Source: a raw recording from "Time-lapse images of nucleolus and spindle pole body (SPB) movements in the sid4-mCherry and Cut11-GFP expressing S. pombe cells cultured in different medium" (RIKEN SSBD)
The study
Live fission yeast grown in five media (YEA with 3% glucose, YEA with 0.04% glucose, YEA with 3% glucose and NH4Cl, EMM, EMMG) were filmed to study how nutrients affect movements in the nucleus. Each medium was imaged on a single day.

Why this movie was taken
It is one of four listed fields in YEA with 3% glucose, taken here as the reference medium. Green: Cut11-GFP, nuclear envelope. Magenta, taken about 5 s after green: a red marker of uncertain identity, listed as Sid4-mCherry (SPB) but probably nucleolar by its width of about 1 µm; do not assume it is the SPB. Overlap is white; cell bodies are only faint background. Spinning-disk confocal, one panel, 512 x 512 px, 0.16 µm per pixel; 61 frames 30 s apart, 0 to 30 min. Each frame is a maximum projection of 41 planes 0.2 µm apart, lightly smoothed, so depth is lost and envelopes can look like mottled discs. Contrast is fixed, with no bleaching or drift correction. Fourteen black frames are missing files, not events. No stimulus is recorded; temperature and time in medium are unknown. The field was not chosen for its content.

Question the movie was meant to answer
How, if at all, do the nuclear envelope and the red-labelled body move or change over 30 min in this medium?

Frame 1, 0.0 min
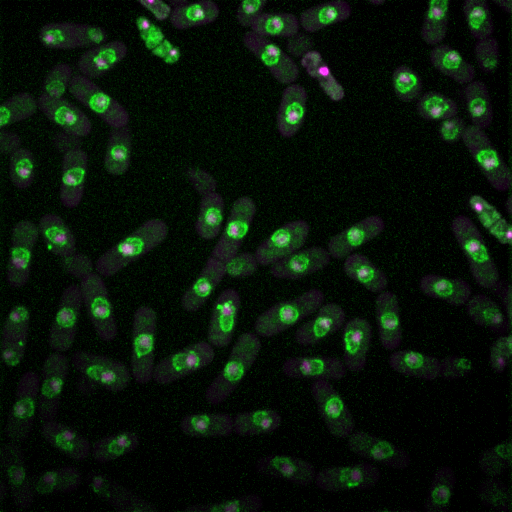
These fission yeast cells each carry a nucleus bounded by an envelope studded with pore complexes. Cut11, a transmembrane nucleoporin, marks that envelope and, as known from other work, also gathers at the spindle pole body from prophase to mid-anaphase (PMC5981266). In interphase, microtubules attached to the envelope normally push against the cell ends, jostling the nucleus while keeping it near the middle. Mitosis is closed: the envelope stretches and divides without breaking down as a whole. The film asks how far the nucleus and its red-labelled body move or reshape in glucose-rich medium.

Most cells look to be in interphase, with a single nucleus about 3 µm across near mid-cell and no elongated mitotic envelope. One cell near the left edge holds two nuclei about 7 µm apart with a Cut11 dot between them, probably the remnant of a bridge from a division just completed. The red body is broad and often lies toward one side of the nucleus, which suits a nucleolus better than a point-like spindle pole body.

Not all nuclei are round. In a few central cells the red body fills a lobe where Cut11 is weaker, as expected if it is nucleolar, because pores are sparser over the nucleolus (PMC8967992). One such lobe carries bright Cut11 blobs, perhaps envelope buds or pore clusters. A few narrow cells with strong diffuse signal and compartment-like interiors are probably sick or dying.

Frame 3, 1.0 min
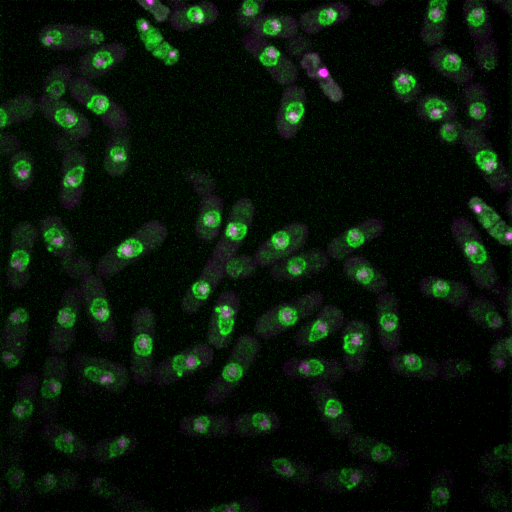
The interphase nuclei are being tugged and reshaped locally without travelling far along their cells. In one cell right of the central cluster, an oval nucleus draws out into a teardrop between 0.5 and 1.0 min, its point aimed at one cell end and its red body staying at the blunt end. A change this fast suggests force on the envelope rather than growth. In other work, the interphase spindle pole body usually sits opposite the nucleolus, so the point may be where microtubules pushing on the far cell end drive the attached pole body outward. Neither structure is labelled with certainty here.

In a two-lobed nucleus nearby, a small Cut11-rich blob at the edge of the lobe without the red body moves outward by 0.5 min and remains protruding, perhaps an envelope bud or short tether. The Cut11 blobs around the central lobed nucleus persist while shifting slightly, so they are lasting structures. Red bodies largely keep their sides, and no nucleus shows mitotic elongation.

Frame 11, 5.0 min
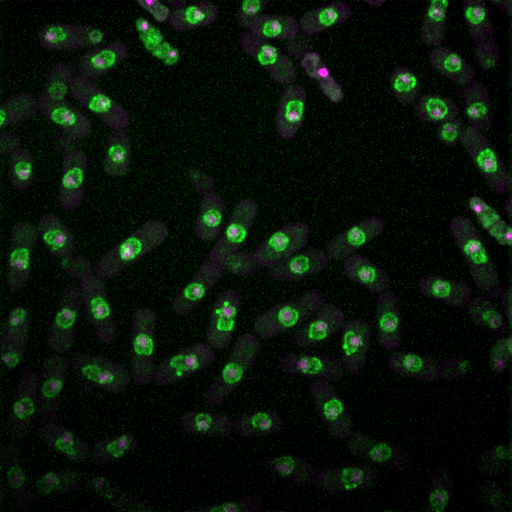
The nuclear envelopes yield to brief pushes and then recover, so their shape seems to reflect a balance between microtubule force and envelope tension. The teardrop nucleus has lost its point by 1.5 min and is nearly round by 3.5 min, then becomes slightly oval again. This rapid recovery supports a transient local force, though rotation under projection could add to the change.

The central lobed nucleus is also pliable: it is long at 3.5 min, and by 4.5 to 5.0 min a waist separates the rounded main lobe from the lobe holding the red body. The red body does not divide or cross over, so this is not mitosis. Perhaps the red-labelled domain resists mixing with the rest of the nucleus. Its Cut11 blobs shift around that lobe but persist, as does the protruding blob on the nearby two-lobed nucleus.

One nucleus left of the lobed one moves about 1 µm, but its whole cell slides with it, so this is not nuclear migration. Elsewhere nuclei stay centred, and none elongates mitotically.

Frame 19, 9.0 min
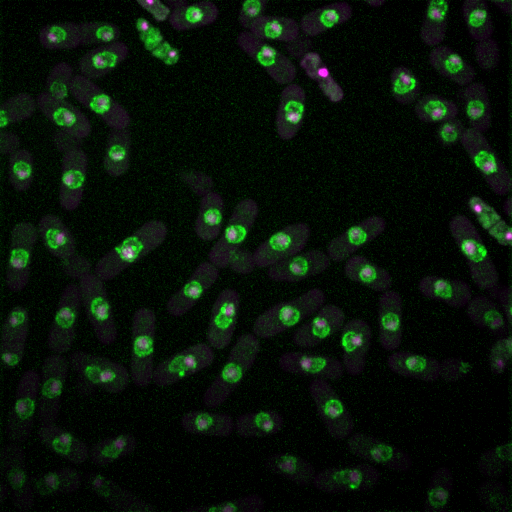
Three nuclei are probably entering mitosis, because Cut11 is gathering into paired foci that fit spindle pole bodies. In the long cell left of the central cluster, one bright focus at 5.0 min has become two by 6.5 to 7.0 min, about 0.8 µm apart, and they separate to 1.4 µm by 9.0 min. In other work Cut11 is recruited to the pole bodies from prophase to mid-anaphase (PMC5981266), and a short spindle lengthens slowly at first (PMC6391065). At roughly 14 µm the cell is also near division length. Weaker spots and a small protrusion at one end, out from 5.5 min, are extra; they may be pore clusters or local envelope distortion, and no pole marker confirms the reading.

A right-hand nucleus holds a bright focus from 5.5 min that resolves into a close pair by 8.0 min, and a nucleus at the top right shows two foci that part from about 1.1 to 1.8 µm. None of the three has elongated.

In the central lobed nucleus, the Cut11 blobs gather at the tip of the red-body lobe by 6.5 to 7.5 min, while the nucleus is long, then lie along that lobe's side at 8.5 to 9.0 min. They could be sliding in the membrane, or the lobe could be rolling beneath the projection. Elsewhere, interphase nuclei flex slightly but stay near their cell centres.

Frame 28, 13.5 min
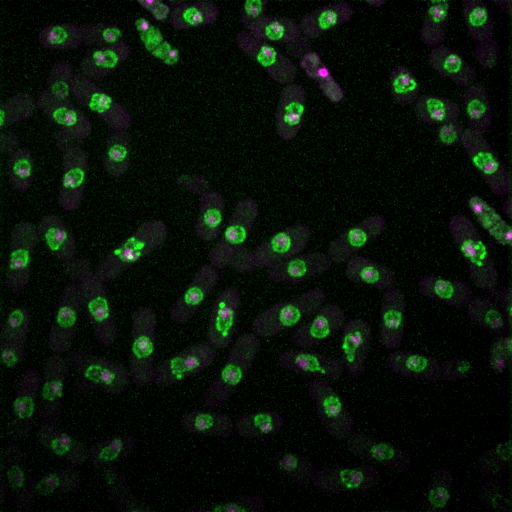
Mitotic entry is advancing in two nuclei while their envelopes bleb. In the long left cell the two brightest Cut11 foci, probably spindle poles, move from about 1.5 to 2.3 µm apart, and more Cut11-rich blebs surround the still compact nucleus. In the right-hand nucleus the paired foci part from 0.6 to 1.6 µm as a row of blebs forms. In other work the fission yeast envelope expands at mitotic entry (PMC4728079), so membrane added before a spindle stretches the nucleus could buckle into blebs; clustered pores could add to them.

Blebs and thin extensions also form without such paired foci. In the central lobed nucleus, the large blob slides from the lobe's side to beyond its tip by 12.0 min. At 12.5 min a thin tether tipped by a Cut11 bead shoots from the opposite end, and by 13.5 min the bead is back against the envelope. Two cells to its right send tails toward a cell end, away from the red body: one comes and goes, the other is new at 13.5 min. Such alignment suggests microtubules drawing out spare membrane. A lower nucleus is pointed at 12.0 min and round again at 13.5 min, so force alone need not leave blebs.

Many neighbours stay smooth, so the response varies between cells; cell-cycle stage, medium, strain or imaging stress could all contribute.

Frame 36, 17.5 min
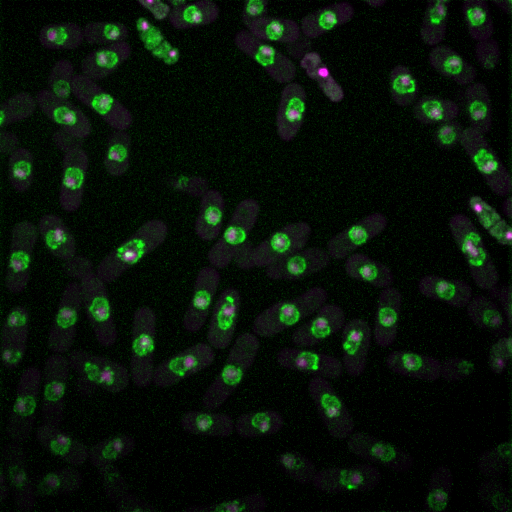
The right-hand nucleus is beginning to divide. Its probable pole foci part from 1.6 µm at 14.0 min to 2.8 µm at 15.5 min, and by 17.5 min the envelope is a bent, two-lobed shape with Cut11 spots over 4 µm apart and the red body stretched between the lobes. In the long left cell the two main foci level off near 2.5 µm while the blebbed nucleus stays compact, as expected of a spindle holding at metaphase length, though no spindle is labelled. A smooth nucleus below it gains a Cut11 focus at 15.5 min and two by 17.5 min, about 1 µm apart, so it too may be entering mitosis.

Other Cut11-rich extensions prove reversible, as expected if force draws out envelope that tension then pulls back. The lower of the two tailed nuclei shortens its tail by 14.0 min and loses it by 15.5 min, leaving a bright spot at the envelope. Its neighbour goes from tailed to tapered to more compact, still carrying blobs, so the clusters seem to outlast the pulling. The nucleus that formed a teardrop early in the film tapers again at 14.5 to 15.5 min and is round at 17.5 min.

A lower-left nucleus keeps its two lobes, with the red body in only one, and the lower nucleus bulges slightly around its red body. The central nucleus shortens, then stretches again, keeping its tip blob. Most other nuclei stay round and centred.

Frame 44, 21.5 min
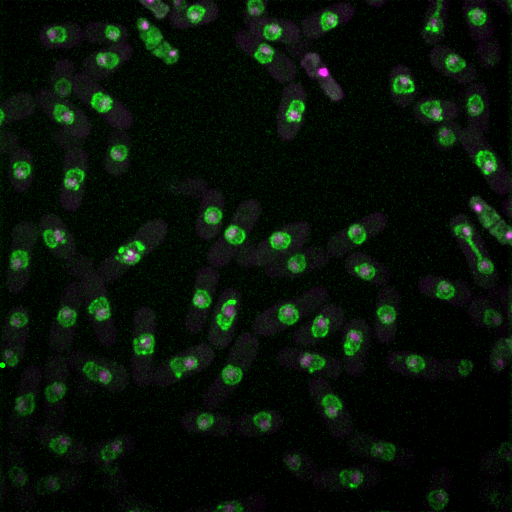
The right-hand nucleus is in anaphase of closed mitosis. Its red body is already in two masses 1.9 µm apart at 18.0 min, as expected for a segregating nucleolus, and its envelope is a dumbbell by 18.5 min. The masses reach 4.0 µm apart at 19.5 min and 6.3 µm at 21.5 min, about 1.3 µm/min, drawing out a thin Cut11-lined bridge. The unlabelled spindle is presumably pushing. A bright Cut11 focus on the pole side of one daughter persists to 20.5 min and is gone by 21.0 min, which fits Cut11 leaving the spindle pole body in mid-anaphase (PMC5981266).

The top right nucleus is dividing too. A neck joins it to a strand running past the field edge by 18.5 min, and the visible daughter moves about 2 µm toward its cell end by 21.5 min while the strand lengthens. Two large Cut11 blobs sit on its pole-facing side; its sister is out of view.

The nucleus below the long left cell widens its two Cut11 foci from about 1.1 to 1.9 µm without elongating, as expected early in mitosis. The long left cell keeps its main foci near 2.5 µm and its nucleus undivided.

Interphase tugging continues alongside: one right-hand nucleus forms a point at 19.5 to 20.0 min and is round again by 21.0 min. The central lobed nucleus still does not divide.

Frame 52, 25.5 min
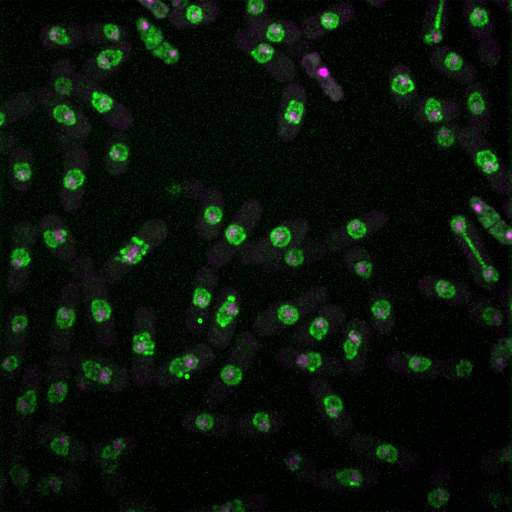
The dividing nucleus at the right is still in anaphase: its daughters move steadily from about 6.3 to 9.1 µm apart, or 0.7 µm/min, toward opposite cell ends. That matches anaphase spindle elongation in wild-type cells in other work, about 0.75 µm/min (PMC6517423), though the spindle is not labelled here. The daughters are compact, each with red signal, while the bridge straightens and thins but stays Cut11-lined and uncut.

The top right daughter travels about 2 µm further toward its cell end. One large Cut11 blob moves to the base of its bridge by 22.5 to 24.0 min, and by 25.0 min only a thickened base remains. This looks like stored envelope or clustered pores being drawn into the bridge; fission yeast mutants with excess envelope also pass membrane and pore clusters into it (PMC8967992).

The long left cell reaches anaphase onset: its red body, single at 25.0 min, shows two masses about 1.2 µm apart at 25.5 min. The nucleus below it keeps two Cut11 foci a little over 2 µm apart and grows blebs from 24.0 min, still undivided.

The two-lobed nucleus right of the central cluster tapers away from its red body at 23.0 to 24.0 min, then shortens, again a reversible pull. The central lobed nucleus keeps its blobs. Two cytoplasmic dots appear only at 25.5 min and are probably detector noise, not shed envelope.

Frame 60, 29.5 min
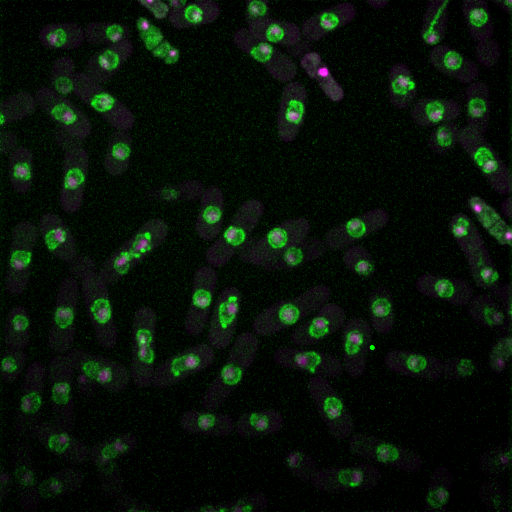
Closed mitosis reaches two stages here: one nucleus finishes dividing while two others separate in anaphase. In the right-hand cell the Cut11-lined bridge is beaded and faint at its middle by 27.0 min, in pieces at 28.0 min and gone by 29.5 min. Its daughters reach nearly 10 µm apart at 27.0 min, then draw back to about 8 µm. In other work, pores in the bridge are dismantled to open the envelope locally and trigger spindle disassembly (PMC8967992); loss of the unlabelled spindle would explain the recoil.

The long left cell pulls its red masses from 2.2 µm apart at 27.0 min to 4.5 µm at 29.5 min, with two nuclei joined by a beaded bridge that takes in several of its blebs. The blebbed nucleus below it elongates by 28.0 min and is a dumbbell by 29.5 min, its red signal in two masses about 2 µm apart.

Three blebbed nuclei have now entered anaphase, so some blebs may be envelope added ahead of elongation. The central lobed nucleus, however, keeps its blobs without dividing.

The top right bridge persists, but its daughter has stopped advancing. In the left-edge cell that began the film with two nuclei, a dark gap deepens between the halves, so the sister cells are separating. Most interphase nuclei stay round and centred.

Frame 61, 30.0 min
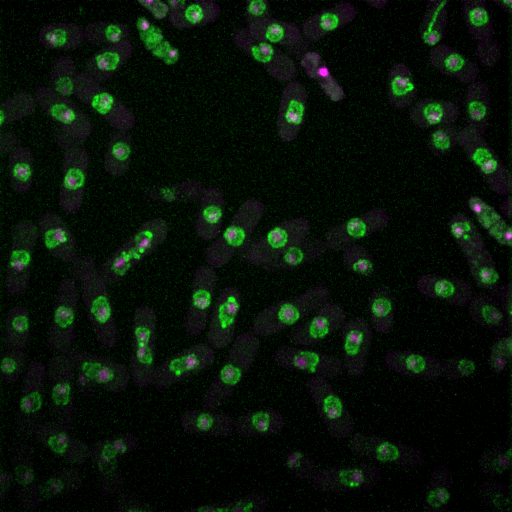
Anaphase continues in two cells while the cell that finished dividing holds its daughter nuclei apart. In the long left cell the nuclei move from about 4.5 to just over 5 µm apart, still joined by a beaded Cut11-lined bridge, presumably pushed by the unlabelled spindle. Below it the dumbbell's waist narrows, with red masses now 2.7 µm apart, so that nucleus too is dividing.

In the right-hand cell the daughters stay about 8 µm apart. One carries a small Cut11 spot on the side facing its sister, perhaps retracted bridge membrane or an envelope bleb. The top right strand persists but bows slightly, perhaps under less tension.

The central lobed nucleus keeps its blobs and remains undivided. Over 30 min, then, most interphase nuclei stayed near mid-cell and flexed reversibly, while large separations came with mitosis. The red body's broad form and segregation suit a nucleolus, though its identity remains unproven.

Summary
Each fission yeast nucleus is a closed envelope positioned by microtubules, and it must stretch and split without breaking down as a whole in mitosis. Most nuclei stayed in interphase for 30 min: they remained near mid-cell, flexed, and kept the red body largely on one side. Some grew points or Cut11-rich tails that reversed within minutes (0.5 to 3.5 and 12.0 to 17.5 min), as expected if unlabelled microtubules draw envelope out and membrane tension pulls it back. A central lobed nucleus kept shifting Cut11 blobs throughout and did not divide.

Four nuclei entered anaphase. Each first gained paired, separating Cut11 foci, probably spindle poles, since Cut11 is recruited there from prophase to mid-anaphase in other work (PMC5981266). A right-hand nucleus was elongating by 17.5 min and its red signal had split by 18.0 min. Its daughters reached nearly 10 µm apart at 27.0 min, the bridge broke up by 28.0 min, and they drew back to about 8 µm. A top right nucleus showed its bridge by 18.5 min, with one daughter out of view. The long left cell split its red body from 25.5 min, and a blebbed neighbour became a dumbbell by 29.5 min.

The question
The movie answers this partly. Interphase envelopes deform locally and reversibly while nuclei stay centred; compare 0.0, 5.0, 17.5 and 30.0 min, when most nuclei remain single and near mid-cell. The red body shifts little within its nucleus, but in mitosis red signal passes to both daughters (18.0 to 25.5 min at the right; 25.5 to 30.0 min in the long left cell). Its breadth and segregation, and the weak Cut11 over it, favour a nucleolus without proving it. Anaphase at 0.7 µm/min (21.5 to 25.5 min) is near the 0.75 µm/min reported for wild-type spindles (PMC6517423). Small movements are uncertain because projection hides depth, the channels are about 5 s apart, and some cells slide. One field in one medium cannot show a nutrient effect, and imaging stress is uncontrolled.

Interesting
1. Paired Cut11 foci preceded nuclear division by about 10 min in three nuclei but about 19 min in the long left cell, where they held near 2.5 µm apart from 15.5 min. That cell may have been delayed in metaphase. Confidence is moderate that the foci are poles, low for a delay. Test: a confirmed SPB marker, tubulin and a checkpoint reporter.

2. Cut11-rich blebs preceded anaphase in three nuclei, and the beaded bridges seemed to take some in. They could be envelope added at mitotic entry (PMC4728079) or pore clusters. Confidence is low to moderate, since the central nucleus kept blobs without dividing. Test: a membrane marker and second nucleoporin, with lipin (Ned1) perturbed.

3. In several lobed nuclei, including the central and lower-left ones, the red body occupies one lobe from the first frame. Perhaps nucleolar chromatin resists mixing, or its envelope is more pliable. The arrangement is fairly clear, the cause a guess. Test: combine nucleolar and chromatin markers in 3D, with microtubules depolymerised.

4. The right-hand bridge broke up just before the daughters recoiled by 1 to 2 µm. Local envelope opening may have let the spindle disassemble, as in other work (PMC8967992). Confidence is moderate for the order, low for the cause. Test: image tubulin with Cut11, and cut the spindle by laser.

